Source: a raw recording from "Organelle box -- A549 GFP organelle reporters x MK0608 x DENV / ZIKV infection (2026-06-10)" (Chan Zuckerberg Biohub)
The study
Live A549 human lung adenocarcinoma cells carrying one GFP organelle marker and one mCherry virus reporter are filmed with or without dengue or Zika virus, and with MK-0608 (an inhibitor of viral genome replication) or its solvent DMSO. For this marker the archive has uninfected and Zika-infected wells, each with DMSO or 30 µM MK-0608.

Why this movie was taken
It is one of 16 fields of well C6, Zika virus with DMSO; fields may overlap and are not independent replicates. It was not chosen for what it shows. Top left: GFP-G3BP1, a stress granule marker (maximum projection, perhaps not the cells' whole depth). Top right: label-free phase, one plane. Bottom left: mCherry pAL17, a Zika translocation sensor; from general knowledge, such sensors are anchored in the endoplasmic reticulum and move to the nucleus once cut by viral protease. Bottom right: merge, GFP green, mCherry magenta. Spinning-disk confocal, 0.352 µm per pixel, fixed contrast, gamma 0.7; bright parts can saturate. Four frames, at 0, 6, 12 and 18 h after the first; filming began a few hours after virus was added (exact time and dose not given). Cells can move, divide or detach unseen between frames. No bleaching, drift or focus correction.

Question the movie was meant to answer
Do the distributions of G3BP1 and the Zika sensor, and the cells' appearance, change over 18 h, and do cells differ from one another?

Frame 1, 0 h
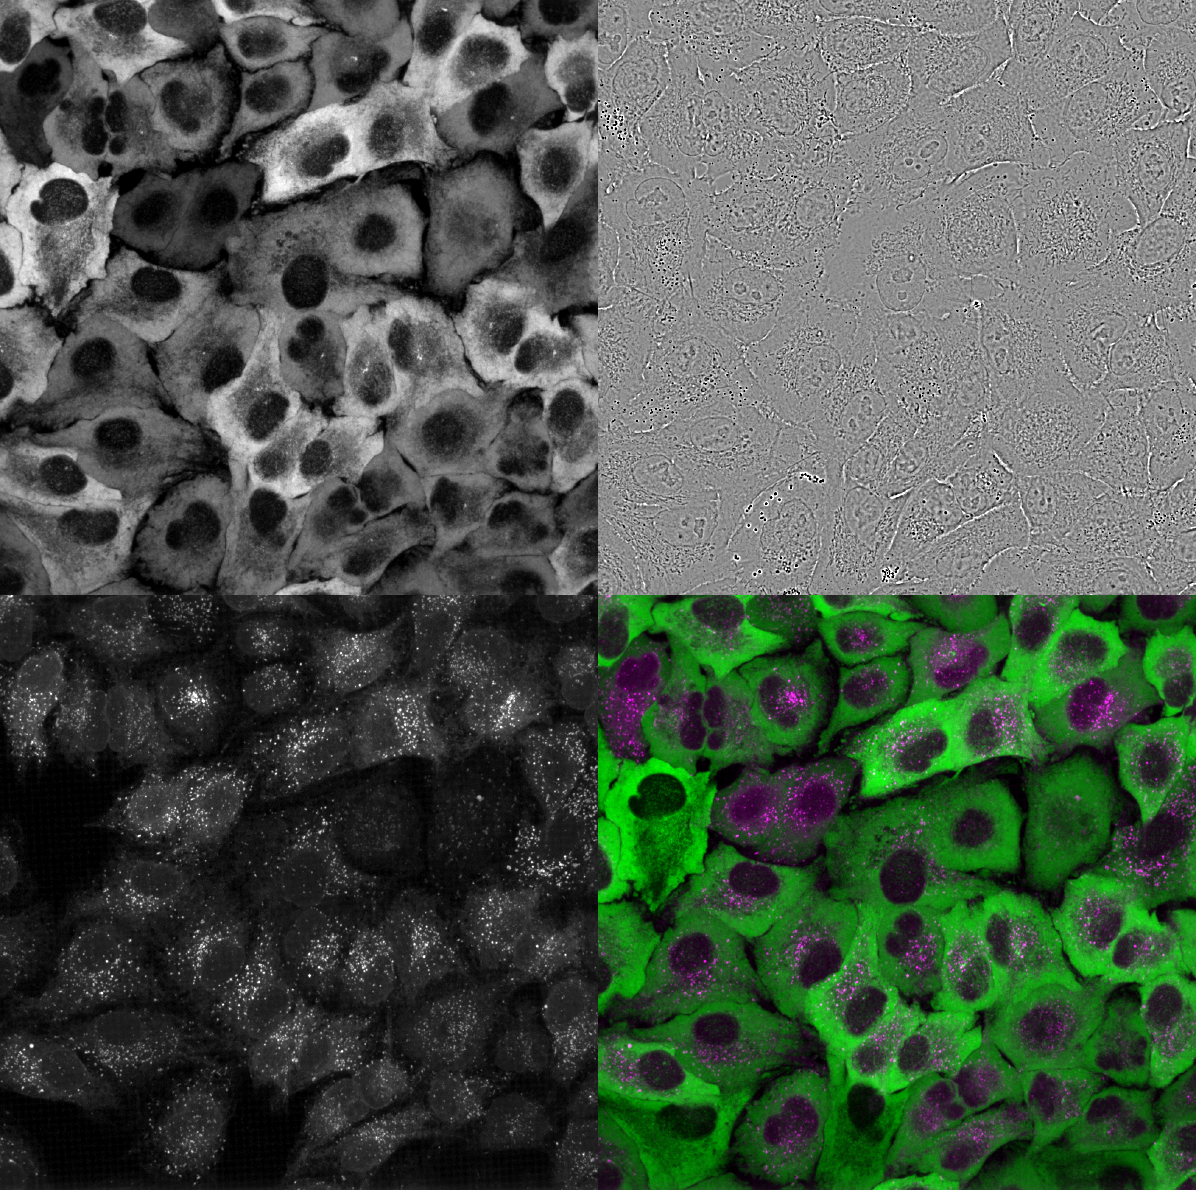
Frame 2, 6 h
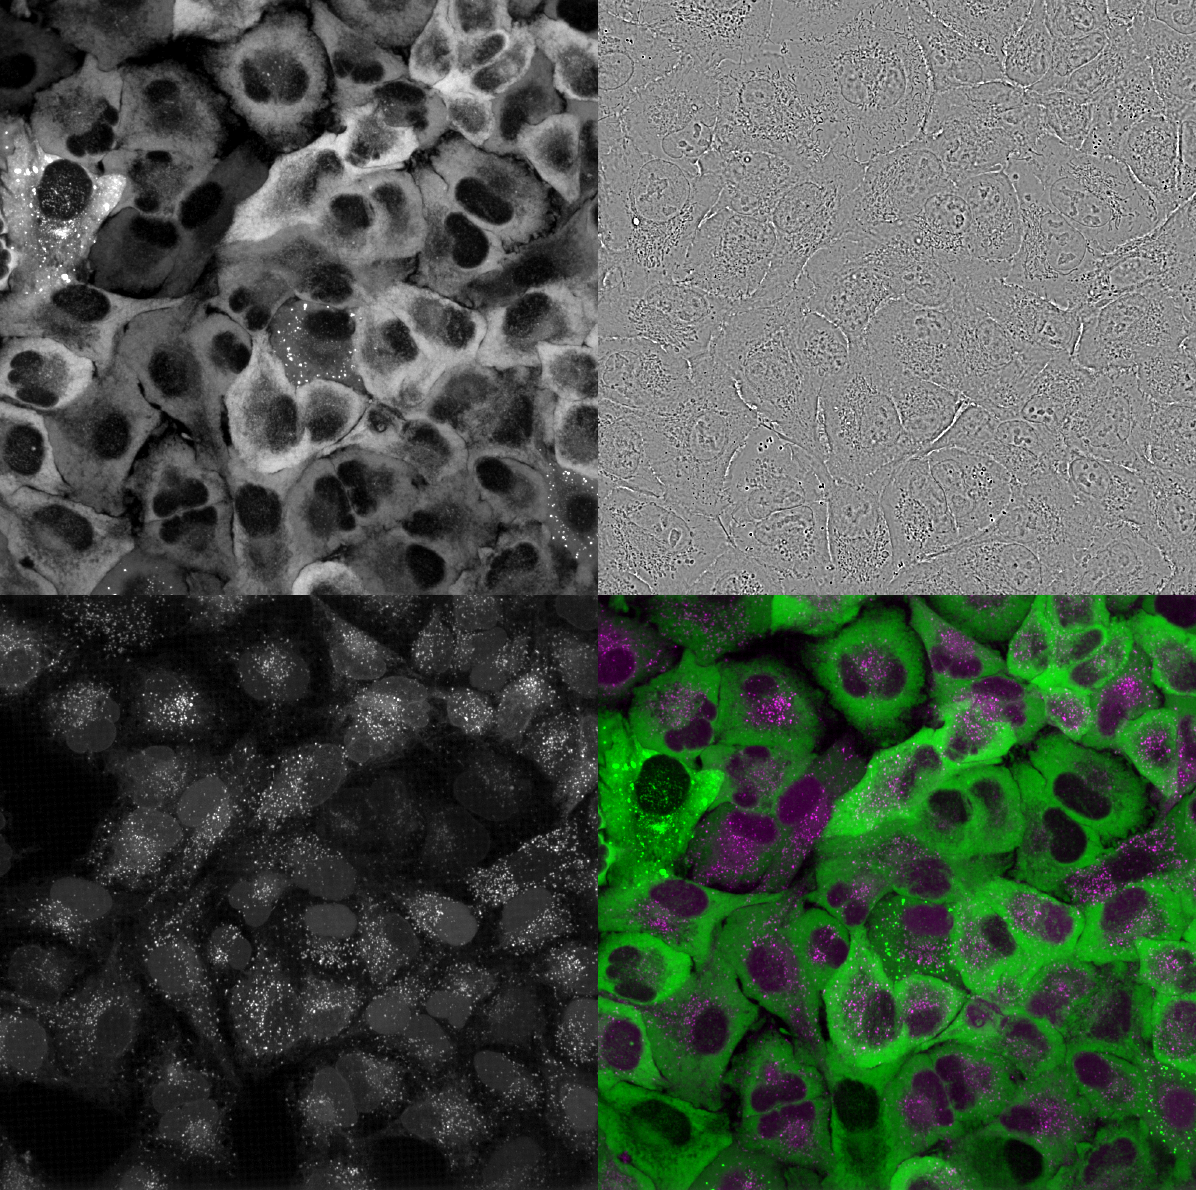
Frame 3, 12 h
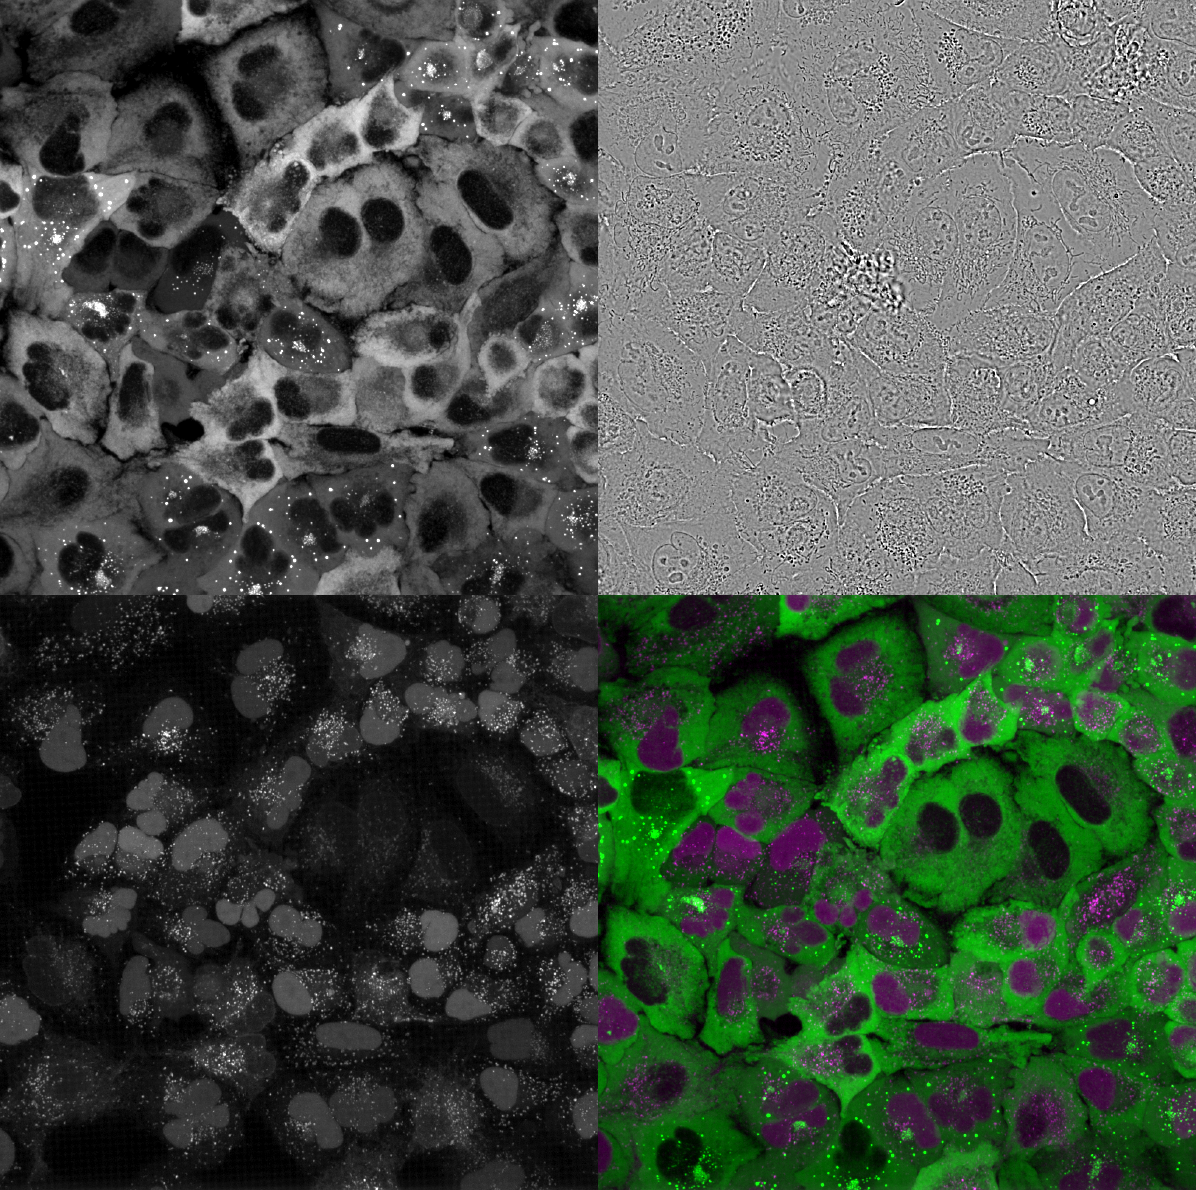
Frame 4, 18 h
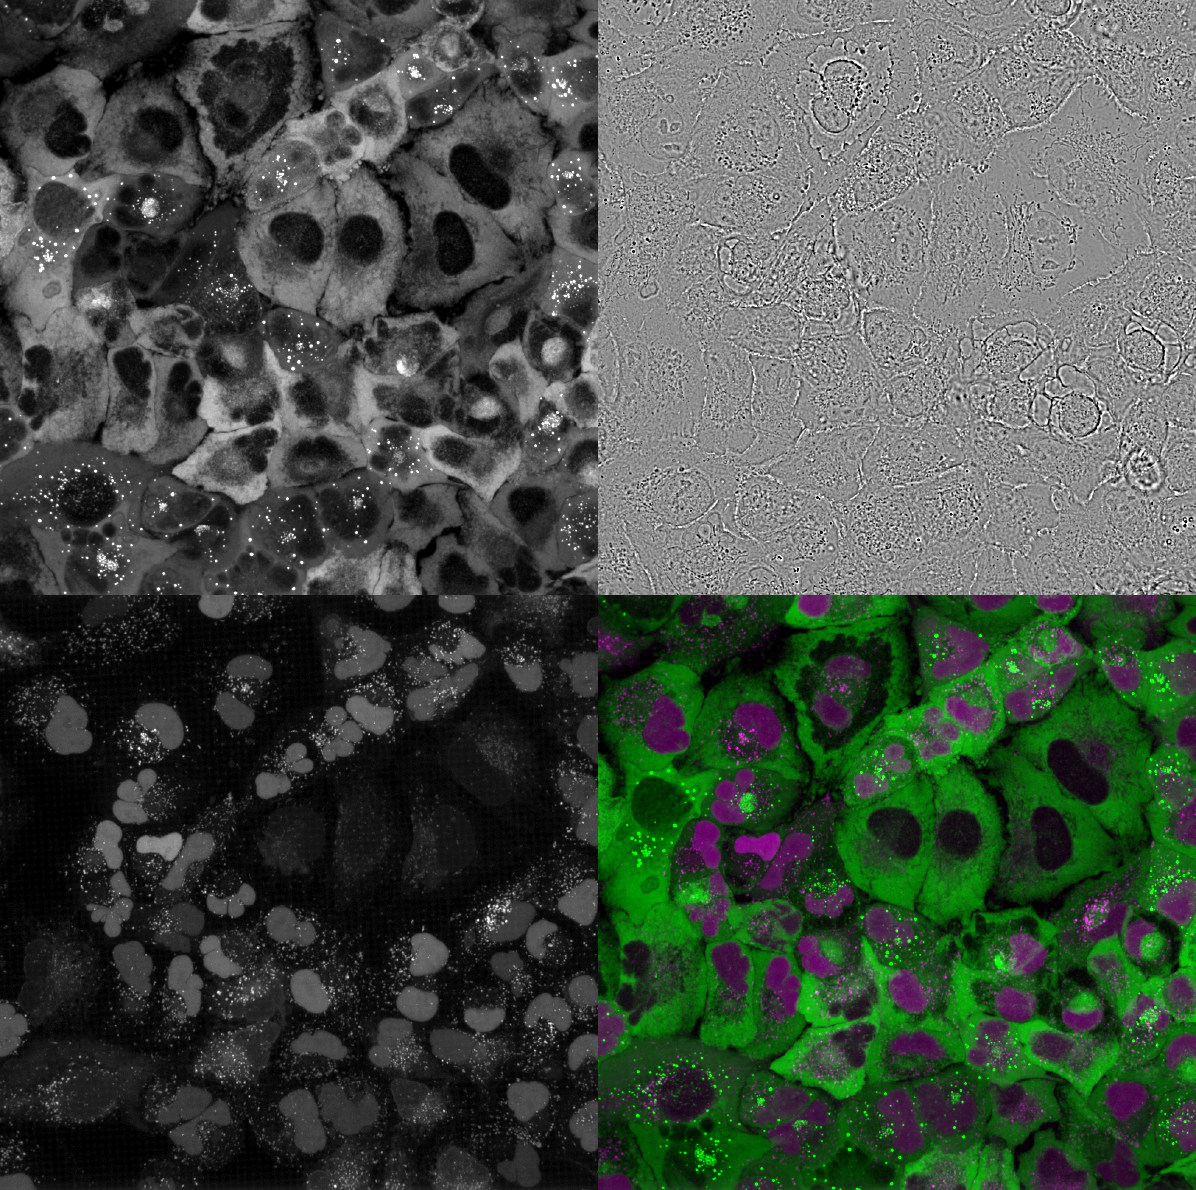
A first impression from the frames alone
Compact G3BP1 masses sit in nuclear hollows, some surrounded by vacuole-like spaces. At 18 h rounded bright masses lie against indented or crescent nuclei, and the clearest lower-right ones are ringed by G3BP1-free spaces matched by round phase outlines. Zika reorganises ER and cytoskeleton beside the nucleus in other work, so the mass may mark a replication compartment. It may equally be cytoplasm squeezed between vacuoles, or granules gathered at the microtubule centre. No ER, viral RNA or centrosome marker decides.

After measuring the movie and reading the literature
Stress-granule protein packs beside some Zika-infected nuclei
In about 12 detected cells among roughly 200 virus-reporter-positive nuclei, all in one Zika-infected well at 18 h, the stress-granule protein G3BP1 forms a compact mass beside the nucleus; what the mass is was not tested, though the known virus replication compartment is the likeliest guess.

G3BP1 is an RNA-binding protein that is normally spread through the cytoplasm and builds stress granules. The first reader saw compact G3BP1 masses in nuclear hollows, some ringed by vacuole-like spaces. They are there.

What they are was not tested. Deciding between a replication compartment, packed cytoplasm and gathered granules needs ER, dsRNA or NS3, centrosome and inert-fluorophore images, which this dataset's G3BP1 movies do not have.

In GFP-only shuffled scoring, 13 of 94 candidates at 18 h in four Zika+DMSO fields were compact masses, against 0 of 38 at 0 h, 0 of 47 uninfected and 0 of 33 with MK-0608. One overlies or lies in a nucleus, leaving 12 beside it, against about 201 reporter-positive nuclear regions. All come from one well. Dented nuclei are not special to infection: 34 of 108 in the uninfected field, 113 of 190 in infected fields at 18 h.

Volume effects stay open. The two vacuole-ringed lower-right cores are no brighter than bright 0 h cytoplasm, whereas three other cores, partly saturated, exceed nearly all of it. One large C6_15 cell, without large vacuoles in GFP, lost cytoplasmic signal and gained a mass several times brighter than its earlier cytoplasm within 6 h, so G3BP1 probably moved there. But 75% of that mass has nuclear-level mCherry, so it lies over or in the second nucleus; the field also dimmed; and the conserved mean depends on the outline, 0.92-1.39. It cannot stand for the 12.

Could the display make it? Maximum projection can blur granules into a mass, stack a mass over a nucleus, and does not give totals. Saturation affects three of 13 masses and cannot create the unsaturated ones. Linearising the gamma was applied throughout. Six-hour gaps hide the formation. Projection and display are the same in the control fields, which show none.

Published Zika compartments sit beside the nucleus, make it bean-shaped and are mature by 24 h (PMC8699624), and gather at the microtubule centre in A549 (PMC13288479). The nearest paper, PMC6613768, already shows G3BP1 with dsRNA in fixed infected Huh7. Accumulation in that compartment is therefore the best guess, about 50%; granule gathering and packed cytoplasm remain live. What is left as new is modest: live A549 cells, late and in few of them, absent in the one uninfected and one drug-treated field.

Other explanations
1. Residual cytoplasm concentrated by vacuolation or shrinkage: about 25% in general, and roughly even for the two vacuole-ringed lower-right cells. For: their cores are at the 93rd-95th percentile of the 0 h field, within ordinary bright cytoplasm; dark surroundings; sharp phase circle. 8 of 13 cores are below the 95th percentile of their 0 h field. Against: cores of 0.88-0.99 (3 cells, partly saturated) exceed almost all 0 h cytoplasm; C6_2 (261,527) lacks comparable clear compartments.
2. Stress granules gathered at the microtubule centre, blurred together in projection: about 20% alone, and overlapping with the main reading. For: 29 granule clusters in the same shuffled scoring, all infected at 18 h, many juxtanuclear; granular texture in several masses; a small juxtanuclear G3BP1 spot in uninfected cells. Against: several masses look smooth.
3. Dying cell with soluble G3BP1 lost and a bound part left: under 10%. For: dim surroundings, vacuoles. Against: nuclear mCherry retained.
4. Overlap along z (mass over a nucleus, nuclear G3BP1, or an overlying cell): under 10% for the 12, but likely or undecided for two masses (C6_0 320,499 and the followed C6_15 cell).

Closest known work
Nearest: PMC6613768 (opened): fixed Zika-infected Huh7; G3BP1 diffuse in mock cells, strongly colocalised with dsRNA and partly NS5 after infection, sedimenting with replication complexes. What is left here: live A549 cells, the 0 h and MK-0608 absence, and the small fraction of cells. No viral marker here, so identity with their sites is untested.
PMC8699624 (opened): Zika ER viroplasm beside the nucleus, toroidal 60%, spherical 19% at 24 h, bean-shaped nucleus; no G3BP1 in passages returned.
PMC13288479 (opened): A549; WNV and ZIKV replication vesicles cluster at the microtubule centre with aggresome features; G3BP1 shown for WNV as stress granules (Fig. 2J), caption does not describe a compact mass.
PMC13517270 (opened): NS3 alone builds a juxtanuclear compartment-like structure.
PMC10754076 (opened): live ER imaging of Zika replication compartments converging by the nucleus; not G3BP1.
PMC11578589 (opened): IGF2BP1/2/3 and YBX1 accumulate in the Zika compartment.
PMC10830107 (opened): G3BP1 condenses viral RNA; reports G3BP1 excluded from the SARS-CoV-2 replication organelle.
PMC9555206 (abstract opening only): Zika-induced vacuoles as a paraptosis signature.

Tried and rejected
Peak/ring score alone: rejected as non-specific. Shuffled scoring was by me on GFP only, and granules may reveal infection, so it is not fully blind. My first measurement excluded nuclear pixels from masses, which hid nuclear overlap; redone without exclusion, it removed one mass and weakened the followed cell. Strict conservation of signal in that cell: narrowed after outline and field checks. The nuclear hollow as an infection sign: rejected, dents occur in uninfected fields. Backward tracking of the lower-right cells: not secure. mCherry as an inert volume control: unsuitable, it is a cleaved, ER-anchored, punctate reporter.

